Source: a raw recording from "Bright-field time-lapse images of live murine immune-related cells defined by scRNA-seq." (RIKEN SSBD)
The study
The depositors filmed single live mouse cells in bright field (Nikon Ti2-E, 20x objective), then isolated each with an automated cell picker and profiled it by single-cell RNA sequencing, which gave its type. One set covers three cell lines (T cell, leukemia, hematopoietic progenitor); the other covers primary peripheral blood mononuclear cells (CD4+ T, CD8+ T and B cells).

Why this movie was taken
It is one of many recordings pairing a cell's live images with its sequencing-defined type; it was not singled out for any event. It shows one primary blood CD4+ T cell. There is no fluorescent marker: grey levels are optical contrast and depend on focus. Single panel, one focal plane, 30 frames 1 min apart, 0 to 29 min. The field is a 32 x 32 µm crop, enlarged 4x (bicubic) from 100 x 100 px, so 0.08 µm per pixel as shown but 0.32 µm as recorded, with one fixed contrast. The crop appears to be re-centred on the cell in each frame (inferred), so travel across the dish cannot be read. No treatment or stimulus is recorded; medium, temperature and substrate are unknown.

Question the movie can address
What do the cell's outline, shape and internal contrast look like over 29 min, and do they change?

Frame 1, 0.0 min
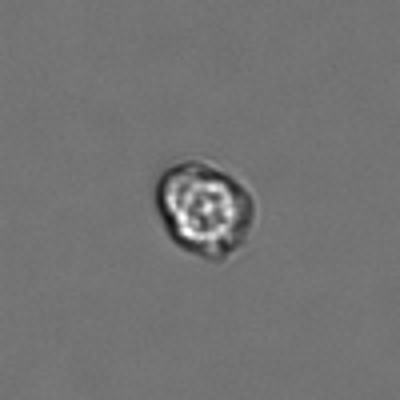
A CD4+ T cell circulates as a small lymphocyte: a nucleus fills most of the cell, a thin rim of cytoplasm holds mitochondria and other organelles, and an actin-myosin cortex under the membrane sets its shape. In other work, resting T cells in blood stay nearly round with short microvilli. When chemokines or adhesive surfaces trigger them, they polarise, with actin pushing out a front and myosin squeezing a rear. No stimulus is recorded here, so the movie asks whether this cell's cortex is quiet or remodels over half an hour, before its RNA is read.

The cell is intact and compact, about 8 µm across, as expected for an unactivated lymphocyte, but it is not a simple sphere. Its outline is slightly angular, and on one flank a paler, low-contrast margin extends beyond the dense body to a blunt corner. This is probably thin cytoplasm, perhaps a small protrusion or ruffle, so the cortex may already be active; one frame cannot show whether it is moving. The ring about 5 µm wide inside is probably the nuclear border, and the spots within it may be clumped chromatin or a nucleolus, although defocus can also create rings and spots. A smaller compartment beside the ring may be organelle-rich cytoplasm or a nuclear lobe.

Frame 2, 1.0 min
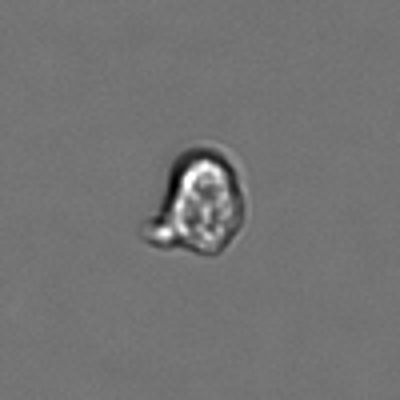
The T cell's cortex is active: within one minute the nearly round cell has become a dome about 8.5 µm long and 6 µm wide, with a knob projecting 2 to 3 µm from one side of its narrower, angular end. Reshaping this fast is best explained by actin and myosin already in place, since new gene expression would take much longer. Myosin probably squeezed the flanks while the cortex yielded or actin pushed elsewhere. The knob could be a pressure-driven bleb, an actin-filled protrusion or an early uropod, the contractile rear of a polarised T cell. A particle stuck to the cell is less likely, because the cell's outline runs into it.

The nucleus has probably deformed with the cell, as the round inner ring has given way to a longer, mottled interior, although rolling or a focus change could add to this. The faint background pattern shifts as one piece behind the cell, so the cell moved about 6 µm in this minute, broadly toward the angular end. Front and rear still cannot be assigned, because moving medium or a drifting stage could have carried it.

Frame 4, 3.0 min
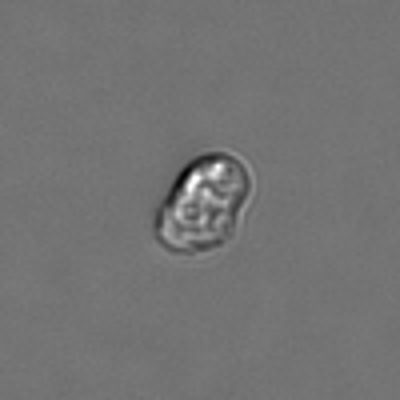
The T cell keeps remodelling its cortex instead of settling into one shape. By 2 min it has taken back the knob and become a compact, blunt triangle about 7 by 8 µm, and by 3 min it has lengthened again to about 9 by 6 µm. Loss of the knob within a minute argues against a stable uropod and fits a short-lived bleb or actin protrusion that myosin pulled back in, although it could have swung out of focus.

The cell now pushes out a broad, pale margin at the end where the knob had been. This is probably thin, organelle-poor cytoplasm, possibly an actin-driven lamella. A shallow waist on one flank suggests local cortical squeezing, with the nucleus probably bending or shifting to fit. The cell's fainter edge and clearer interior may mean it has flattened, but a focus change could do the same. Successive protrusions at one end hint at polarity; rolling could mimic this, and front and rear remain unknown.

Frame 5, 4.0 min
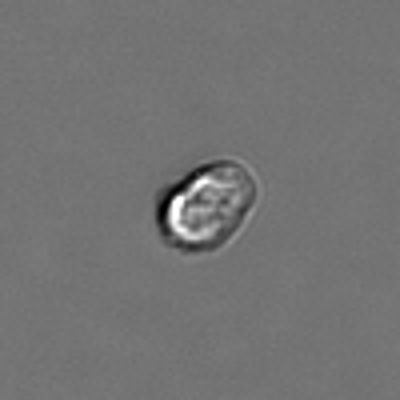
The T cell has drawn in its broad pale margin and smoothed into an oval about 8.5 by 6 µm, so that protrusion lasted only a minute or two. Cortical myosin probably pulled the thin cytoplasm back and rounded that end up. The end now has a thick, steep edge, but the same flank of the cell was already the darker one at 1 to 3 min, so uneven lighting, rather than retraction, may give it that look. The waist on one flank has relaxed and only a shallow notch remains on the other, so the squeeze was local and brief rather than a fixed constriction.

The interior is again a mottled oval with a strong border, probably the nucleus recovering a more compact shape, and it sits toward the retracted end. A paler cap of probable cytoplasm now lies at the opposite end. This weakens my earlier hint of polarity: the cell may be switching its active side, or it may simply have turned, since its long axis has also tilted.

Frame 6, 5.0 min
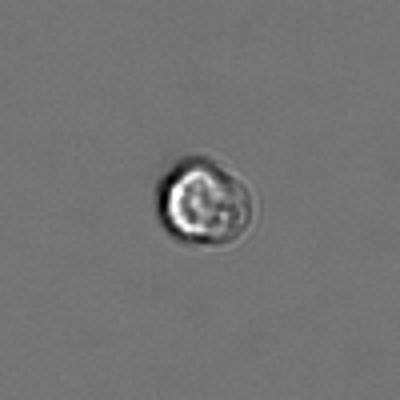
The T cell has shortened from an oval to a compact body about 7.5 by 7 µm, while the pale cap persists and now bulges as a smooth, rounded lobe. A shallow shoulder separates the lobe from the denser body. The cortex has probably contracted along the long axis and moved cytoplasm into a weaker or actin-extending region. The smooth contour fits a broad bleb as well as a lamella, and rotation that foreshortens the oval could explain part of the change.

The probable nucleus occupies the denser side, its border now tapering toward the shoulder. Coarse spots cluster where it meets the lobe, perhaps mitochondria or vesicles gathered beside the nucleus, though chromatin or focus could produce them too. Nucleus on one side and pale cytoplasm on the other has now lasted two frames, modest support for a polarity axis. The steep edge keeps its direction as the cell reshapes, which again points to uneven lighting rather than to a structure of the cell.

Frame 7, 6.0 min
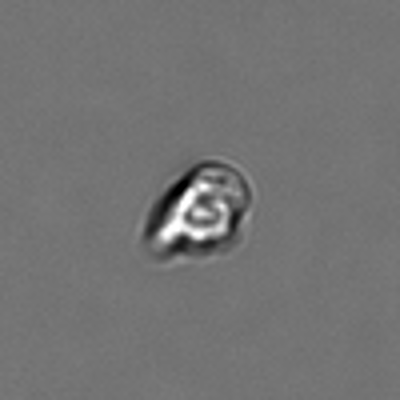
The T cell has gone from compact to clearly polarised in one minute, stretching to about 10 by 6.5 µm, with a broad rounded cap at one end and a tapered tail, 2 to 3 µm long, at the other. This resembles the hand-mirror shape of migrating T cells in other work, where actin extends the front and myosin draws the rear into a uropod. The pale cap has now lasted three frames, though its direction has swung, so it may be a leading lamella and the tail a new uropod. The little travel there is does not support this: against the background the cell moved only about 2 µm in this minute, more toward the tail's side than the cap's, and it may have been carried. The tail could instead be a brief protrusion or a point held by adhesion.

The probable nucleus sits between them as a tighter ring, and notches lie where the cap and tail join the body, suggesting local cortical squeezing. Rotation alone cannot easily explain the new tail, so the case for an axis is stronger.

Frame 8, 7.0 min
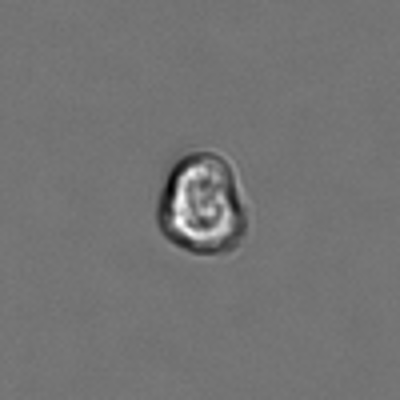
The T cell has withdrawn its tail within a minute and shortened to a bell shape about 8 by 7 µm, so its hand-mirror form was not held. The base where the tail had projected is now broad and rounded, as if cortical myosin pulled the tail in or a brief adhesion let go. That weakens my earlier reading of the tail as a new uropod, which in migrating T cells usually persists; tilting out of focus could hide part of it, but the whole outline has changed too.

The cap has narrowed into a smooth dome and no longer stands apart from the body, so its cytoplasm has probably flowed back around the nucleus. A small, low-contrast shelf at one corner of the base may be a new thin protrusion. The tight inner ring has given way to a longer, mottled oval, consistent with the nucleus relaxing as the squeeze eased, although focus could contribute. So far, polarity looks transient.

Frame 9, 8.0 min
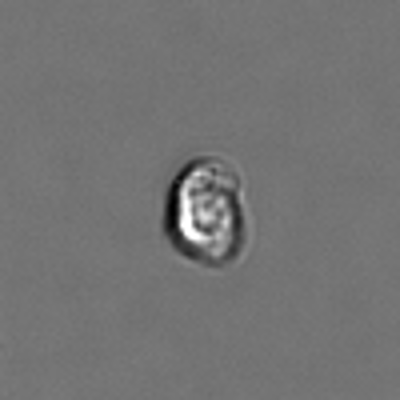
The T cell has squeezed in its broad base and lengthened again, from a bell to an asymmetric oval about 9 by 6.5 µm. The small shelf at the base corner is gone, so it was a short-lived protrusion, and that end now narrows to a blunt point. Cortical myosin probably tightened around the base and pushed cytoplasm along the cell, though a slight roll could also narrow the outline.

At the opposite, domed end, a pale, thin-edged lobe bulges from one shoulder, with a notch below it and a few small spots inside, possibly vesicles or mitochondria. It could be a bleb or a new actin-driven lamella. It lies at the same end as the 6 min cap, so calling polarity transient was too strong: the tail was brief, but a weak axis may persist. The inner ring is compact again, only 3 to 4 µm across; that is small for a whole nucleus, so it may be part of one, or a focus effect.

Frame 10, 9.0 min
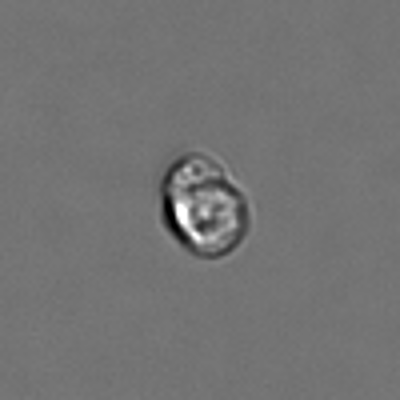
The T cell has gathered its probable nucleus and cytoplasm into two distinct compartments. The small shoulder lobe seen at 8 min has become a rounded cap over the whole domed end, about 5 µm wide and 2 to 3 µm deep. The opposite end has lost its blunt point and rounded up, so cortical myosin has probably driven cytoplasm past the nucleus into the cap, though a slight roll could also expose it better.

A dark curved boundary now separates the cap from a mottled body about 6 µm across. That size fits a whole nucleus, so the smaller ring at 8 min was more likely internal chromatin or focus contrast. The cap contains discrete spots, probably vesicles or mitochondria, which argues against a thin, organelle-poor lamella or a fresh bleb. In migrating T cells, many organelles gather behind the nucleus, so this cap could be the rear, and my 6 min reading of it as a leading lamella is weaker.

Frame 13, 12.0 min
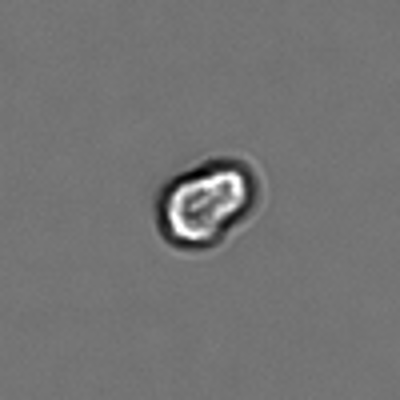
The T cell makes its largest displacement so far while it pushes out and retracts a side foot and then pinches at the waist. At 10 min the foot projects about 2 µm from the end opposite the cap; its blur suggests it reached out of the focal plane or was moving. It is gone by 11 min, like the 6 min tail, so it was probably a bleb or actin protrusion rather than a lasting uropod. Against the background, the cell then moves about 10 µm in one minute and 12 µm in the next, broadly along its long axis and away from where the cap lay. Such speeds are above the 6.2 µm/min median of naive T cells in lymph node (PMC10672806), so this is either a fast amoeboid burst or a cell that let go and was carried.

The cell lengthens to about 9 by 6 µm with an indented flank at 11 min. At 12 min a waist still separates a larger lobe from a smaller one, but the long axis has swung strongly and now lies across the path, which fits a loose, turning cell better than one crawling on a firm grip. Myosin may be squeezing the cortex around the nucleus.

The cap's dark boundary has faded, so its organelle compartment may have merged with the body. The thick, nearly even rim at 12 min suggests the cell lifted or focus shifted, masking thin margins.

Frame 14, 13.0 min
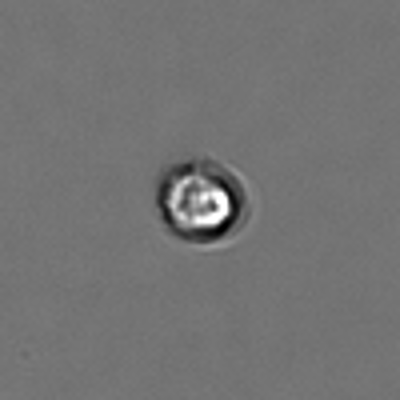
The T cell has lost its waist and two-lobed form within a minute, rounding up to a dense body about 6.5 to 7 µm across. Cortical tension has probably relaxed at the waist and evened out, letting the smaller lobe merge back. Alternatively, the cell may have tipped on end so that its long axis points toward the objective; the smaller outline and rearranged interior fit that too.

Rounding is not complete quiescence: a faint crescent about 1 µm wide now borders the flank where the smaller lobe had been, starting at a small break in the rim. It may be a thin actin-rich margin left or spread there, or a lobe lying above or below the focal plane. A defocus fringe is possible, but its one-sidedness makes it less likely to be uniform defocus.

The probable nucleus can no longer be outlined with confidence among the inner patches. The cell has not held any elongated axis so far, which supports repeated, transient remodelling over stable polarity.

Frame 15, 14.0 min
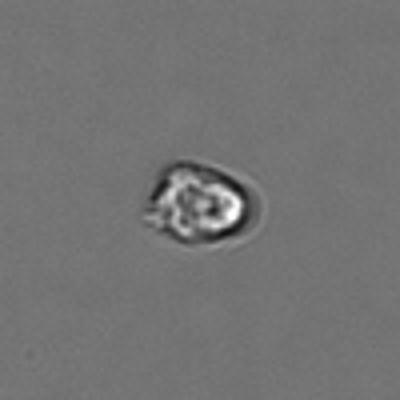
The T cell has broken its rounded shape and stretched again within a minute, to a blunt wedge whose dense body is about 8 by 6.5 µm. Its two ends now differ. The smooth, narrower end carries the pale crescent, now about 1.3 µm deep, on roughly the side where it lay at 13 min. The broader end has a gap in its rim, where a frayed tuft of one or two fine processes projects 1 to 1.5 µm.

The crescent is probably a thin, actin-rich margin, and the tuft could be microvilli, a small uropod or strands still held by adhesion as myosin pulls that end in. That would make the smooth end the front, but the cell moved less than about 0.5 µm against the background in this minute, after about 5 µm in the minute before, so it reshaped almost in place and travel names no front. A one-sided optical fringe could still mimic the crescent.

A ring about 4 µm wide fills the smooth end, perhaps part of the nucleus, with patches of probable organelles toward the tuft. The cell may simply have tipped back from standing on end, but the new tuft suggests that the cortex also remodelled.

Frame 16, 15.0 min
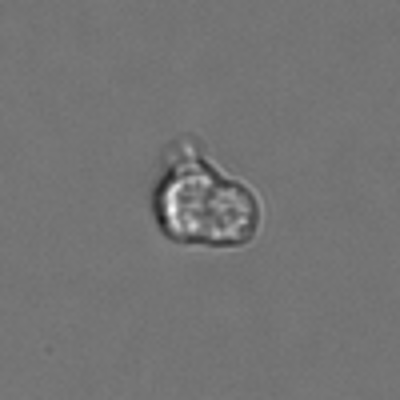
The T cell has drawn in the smooth, crescent-bordered end and split its body into two broad lobes, while pushing out a thin protrusion near the side that held the tuft. The body is about 8 by 7 µm, with a notch on one flank facing a shallower dent on the other, so myosin may again be squeezing a waist, as at 12 min.

The new protrusion is a faint, rounded veil about 3.5 µm wide and 2 µm deep, with a streak inside, and it emerges through a gap in the thick rim. It could be a bleb or a thin actin-rich lamella, blurred because it reaches out of focus. The tuft may have widened into it as the cell turned, or been withdrawn and replaced.

The crescent has shrunk to a narrow fringe, so my 14 min guess that the smooth end was the front now looks weak. The larger mottled lobes may each hold part of a bent nucleus, or one may be mostly organelles; their contrast cannot decide.

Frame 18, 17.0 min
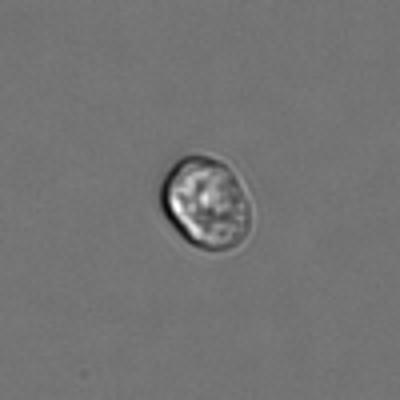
The T cell first withdraws its veil, then gathers granular cytoplasm into a lobe, and finally merges that lobe back into the body. By 16 min the veil's site is sealed by a smooth, thick rim, so it lasted about a minute. At the opposite end, a thin-edged lobe about 5 µm wide and 3 µm deep, packed with probable vesicles or mitochondria, stands behind a notch. By 17 min cortical tension has smoothed the cell into an oval about 8 by 6.5 µm, though rolling could contribute.

A faint speck near the cell shifts together with the background pattern, so it is not drifting on its own. Against both, the cell has moved roughly 3.5 µm in two minutes, away from the granular lobe and broadly toward the veil's side. That would make the lobe a trailing, organelle-rich rear, like the 9 min cap, and the veil a possible leading protrusion. In other work, mitochondria and endo-lysosomes do move to the uropod of migrating T cells (PMC13503823). Passive drift of the cell would undo this reading.

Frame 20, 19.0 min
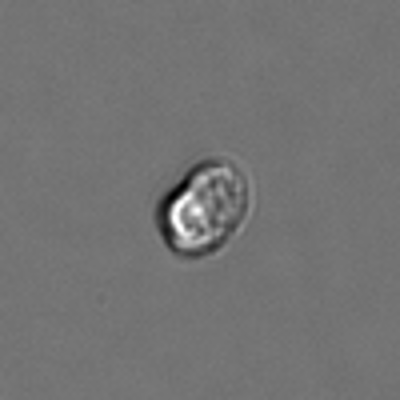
The T cell's cortex pinches again, then smooths out in a new direction. At 18 min a notch 1 to 2 µm deep bends the cell into a boot, setting off a smooth lobe about 4 µm wide, and a blunt corner juts from the opposite flank. Myosin probably tightened the cortex beside the nucleus and pushed cytoplasm into the lobe, although actin could have extended it. By 19 min the deep notch has gone, leaving an oval about 8.5 by 6.5 µm with shallow dents on both flanks. Its long axis has swung by more than 45°, so the cell has probably pivoted as well as reshaped.

Against the background and the speck, which shift together, the cell moved only about 1 µm in the first minute, then 6 µm in the next, broadly away from the lobe. That fits pinching followed by a forward surge, with the lobe as rear, and matches the 6.2 µm/min median of naive T cells in lymph node (PMC10672806). Flow could equally have carried the cell, so active migration remains unproven.

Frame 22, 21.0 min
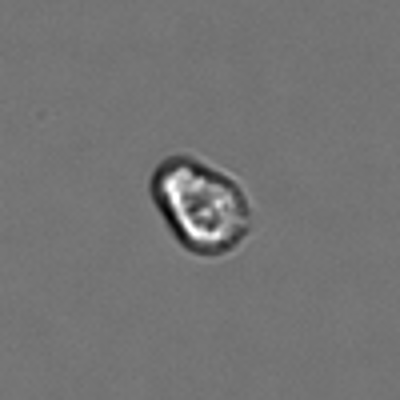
The T cell keeps shuttling cytoplasm around its probable nucleus. By 20 min it is a teardrop about 8 by 6 µm. A smooth pale crescent, about 1.5 µm deep, lies beyond the nuclear ring at the broad end, while a notch sets off a small, ragged, thin-edged lobe at the narrow end. By 21 min both have gone and the cell is an oval about 9 by 6 µm, its long axis swung by well over 45°. The thick rim could mean that it drew in these margins, rolled or lifted out of focus. A gap in the rim, with a faint wisp beyond, may be a new fine protrusion, as at 14 to 15 min.

Against the background, the cell moved about 7 to 8 µm in each minute in a nearly constant direction, with the 20 min crescent leading and the ragged lobe trailing. That fits amoeboid migration with an actin-rich front. However, such steady displacement while the body axis swings also fits flow carrying a loosely held cell, so my 19 min pinch-then-surge idea is weaker.

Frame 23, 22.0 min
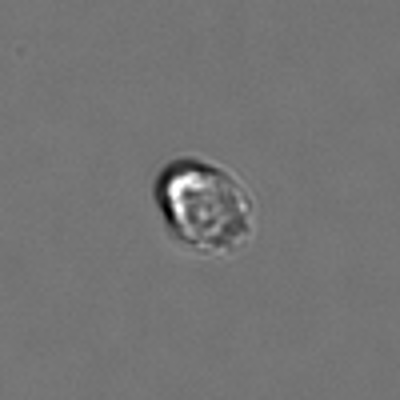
The T cell has probably let one end spread into a thin, granular margin while the opposite end stays tall and rounded. The cell is still an oval, about 8.5 by 6.5 µm. Its steep rim survives around the rounded end, but gives way at the other to a faint, ragged edge with small bright knobs, probably ruffles, short blebs or peripheral vesicles. The steep side is the one that has looked darker through most of the recording, so lighting exaggerates the contrast between the ends, but the knobs are new. The gap and wisp at 21 min lay on this side, so a local protrusion may have widened as actin pushed out or the cortex loosened. The long axis and a central spot inside a dark ring, possibly a nucleolus within the nucleus, have largely held, making a full roll less likely. A tilt bringing that end into focus could still explain the contrast.

Against the background, the cell moved about 5 µm, broadly toward the ragged end. That weakens my idea that granular, thin-edged lobes mark the rear, although passive drift remains possible.

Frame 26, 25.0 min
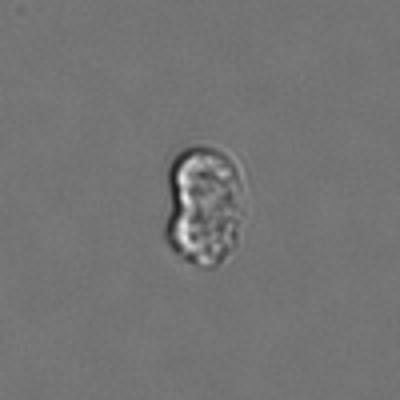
The T cell has pulled in its ragged margin, spread again at nearly the same end, and then pinched into two lobes. By 23 min it is a compact oval about 8 by 7 µm, with only a small knobbed tuft at the far corner. By 24 min a pale, thin-edged granular lobe fills almost half the cell, and a shallow notch appears on the flank where it meets the denser body. By 25 min that notch is deeper and the cell is a bean about 9.5 by 6 µm. Myosin has probably tightened the cortex there while cytoplasm and organelles moved into the lobe. The lobe's rim is steeper on the notched side, but that is also the side that lighting usually darkens, so it is weak evidence for thickening. Rolling could contribute. The 22 min nuclear ring can no longer be traced.

Against the background, the cell slowed to about 0.5 to 2 µm per minute, perhaps because it gripped better or flow eased. It still moved broadly toward the granular lobe, so reading such lobes as the rear now looks unreliable.

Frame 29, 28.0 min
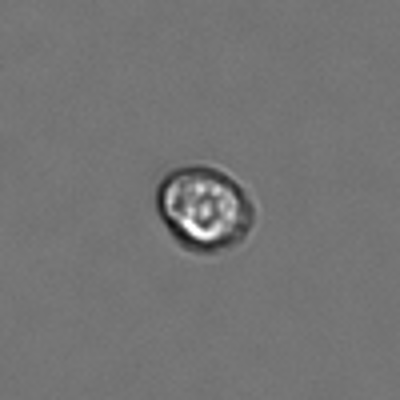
The T cell fanned one end out into a ragged margin, pinched at the waist, then collapsed into a rounded body. By 26 min the granular lobe flares to about 6 µm wide beside a 4.5 µm neck, with fine folds at its edge, probably actin ruffles or short blebs on thin cytoplasm. By 27 min the skirt has smoothed and the cell has shortened to about 8 µm. A new notch opposite the older dent and a dark boundary between the lobes suggest myosin tightening there, with the nucleus perhaps in the smoother lobe.

This two-lobed axis lasted from 24 to 27 min, longer than most earlier ones, so the cell can hold polarity briefly. The speck has left the field, but the background still shows travel: about 3 to 3.5 µm per minute until 27 min, broadly toward the ragged lobe, then about 1 µm as the cell rounded. That fits the ragged lobe as a leading margin, though drift cannot be excluded. By 28 min the cell is an oval about 8 by 7 µm with a pale cap about 1 µm deep, perhaps the lobe's remnant. Cortical contraction or lost adhesion could explain the rounding, though the thicker rim and turned axis also fit tipping or lifting.

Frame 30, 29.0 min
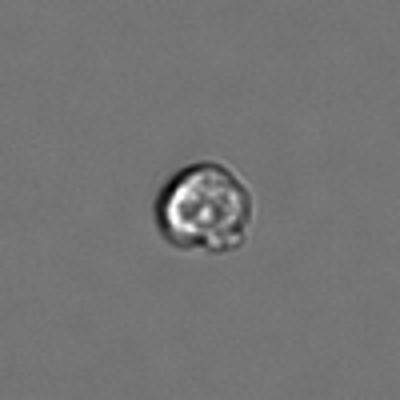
The T cell has broken its rounding again within a minute, pushing a two-knobbed protrusion about 3 µm wide and 1.5 µm deep from an otherwise smooth, domed body about 8 by 7 µm. Notches flank its base, so myosin may be tightening the cortex there while cytoplasm fills paired blebs; short actin ruffles or a small uropod would look similar. The pale cap lay next to this site and has shrunk to a narrow fringe, so it may have been gathered into the knobs. The central spot within a darker surround, possibly a nucleolus, has stayed in place, which makes a full roll less likely, though a tilt could expose the knobs.

Over 29 min the cell kept its size and sharp border while protrusions formed and mostly retracted within minutes. That fits a live, motile cortex with brief polarity better than progressive death blebbing. Against the background it covered about 100 µm, in bursts of up to 12 µm per minute, and ended about 83 µm from its start in one prevailing direction. A B cell filmed in the same way stayed round yet shifted about 8 µm per minute, so flow or stage drift may supply much of this. What drives the cortex, and how much the cell crawled, remain unknown.

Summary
A CD4+ T cell wraps its large nucleus and thin cytoplasm in an actin-myosin cortex. In other work, actin pushes protrusions out, while myosin squeezes the cell and pulls them back. Here the cortex never settled for more than a few minutes. The nearly round cell (0 min) became a dome with a knob (1 min), then a hand-mirror shape about 10 µm long with a tail (6 min), which it withdrew by 7 min. An organelle-rich cap stood apart from the probable nucleus at 9 min. The cell shifted about 22 µm between 10 and 12 min, pinched at 12 min, rounded at 13 min, sent out a veil at 15 min and bent into a boot at 18 min. A two-lobed axis lasted from 24 to 27 min before the cell rounded (28 min) and pushed out paired knobs (29 min). Myosin squeezing and actin pushing probably drove these shape cycles, using proteins already present, but neither was labelled. Rolling, tilting and focus shifts probably contributed.

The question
The movie answers this partly. The outline clearly changes: the cell is nearly round and slightly angular at 0 min, elongated with a tail at 6 min, compact at 13 min, an indented oval at 19 min and a dome with knobs at 29 min. It stays roughly 6.5 to 10 µm across with a sharp border, so the changes are repeated and mostly reversible; its projected area averages about a tenth less in the last ten frames than in the first ten, which thin or defocused margins could explain. A B cell filmed in the same way stayed round (length/width at most 1.1, against a mean of about 1.3 here), so imaging alone does not create such shapes. Internal contrast also changes, from a ring with spots (0 and 6 min) to patches (13 min) and a mottled interior (19 min). One focal plane cannot separate nuclear deformation or organelle movement from rotation and defocus, and uneven lighting keeps one side of the cell darker in most frames.

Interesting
1. Protrusions usually lasted one or two minutes, but the two-lobed axis held from 24 to 27 min. The cell may repeatedly start polarity without stabilising it. I am confident of the short lifetimes, less so of polarity. Imaging F-actin and myosin in 3D every few seconds, with and without chemokine or a myosin inhibitor, would test this.

2. Waists and notches recurred (12, 15, 18, 25 and 27 min), often beside the probable nucleus. The cortex may squeeze cytoplasm and organelles past a stiffer nucleus. Confidence is moderate for the notches, low for the mechanism. DNA and mitochondrial dyes with labelled myosin would show whether myosin gathers there before organelles move.

3. Although the crop follows the cell, the faint background pattern, and a speck that moves with it, reveal travel: about 100 µm of path, mean 3.5 µm per minute, with bursts at 10 to 12 min (10 to 12 µm per minute) and 18 to 22 min (5 to 8), ending about 83 µm away. Confidence in this relative displacement is high. Confidence that the cell crawled is low: the mean lies below the 6.2 µm/min median of naive T cells in lymph node (PMC10672806), but a round B cell from the same collection shifted about 8 µm per minute, and the travel direction kept no fixed relation to the body axis. Uncropped fields with fixed beads and neighbouring cells would separate crawling from flow or stage drift.

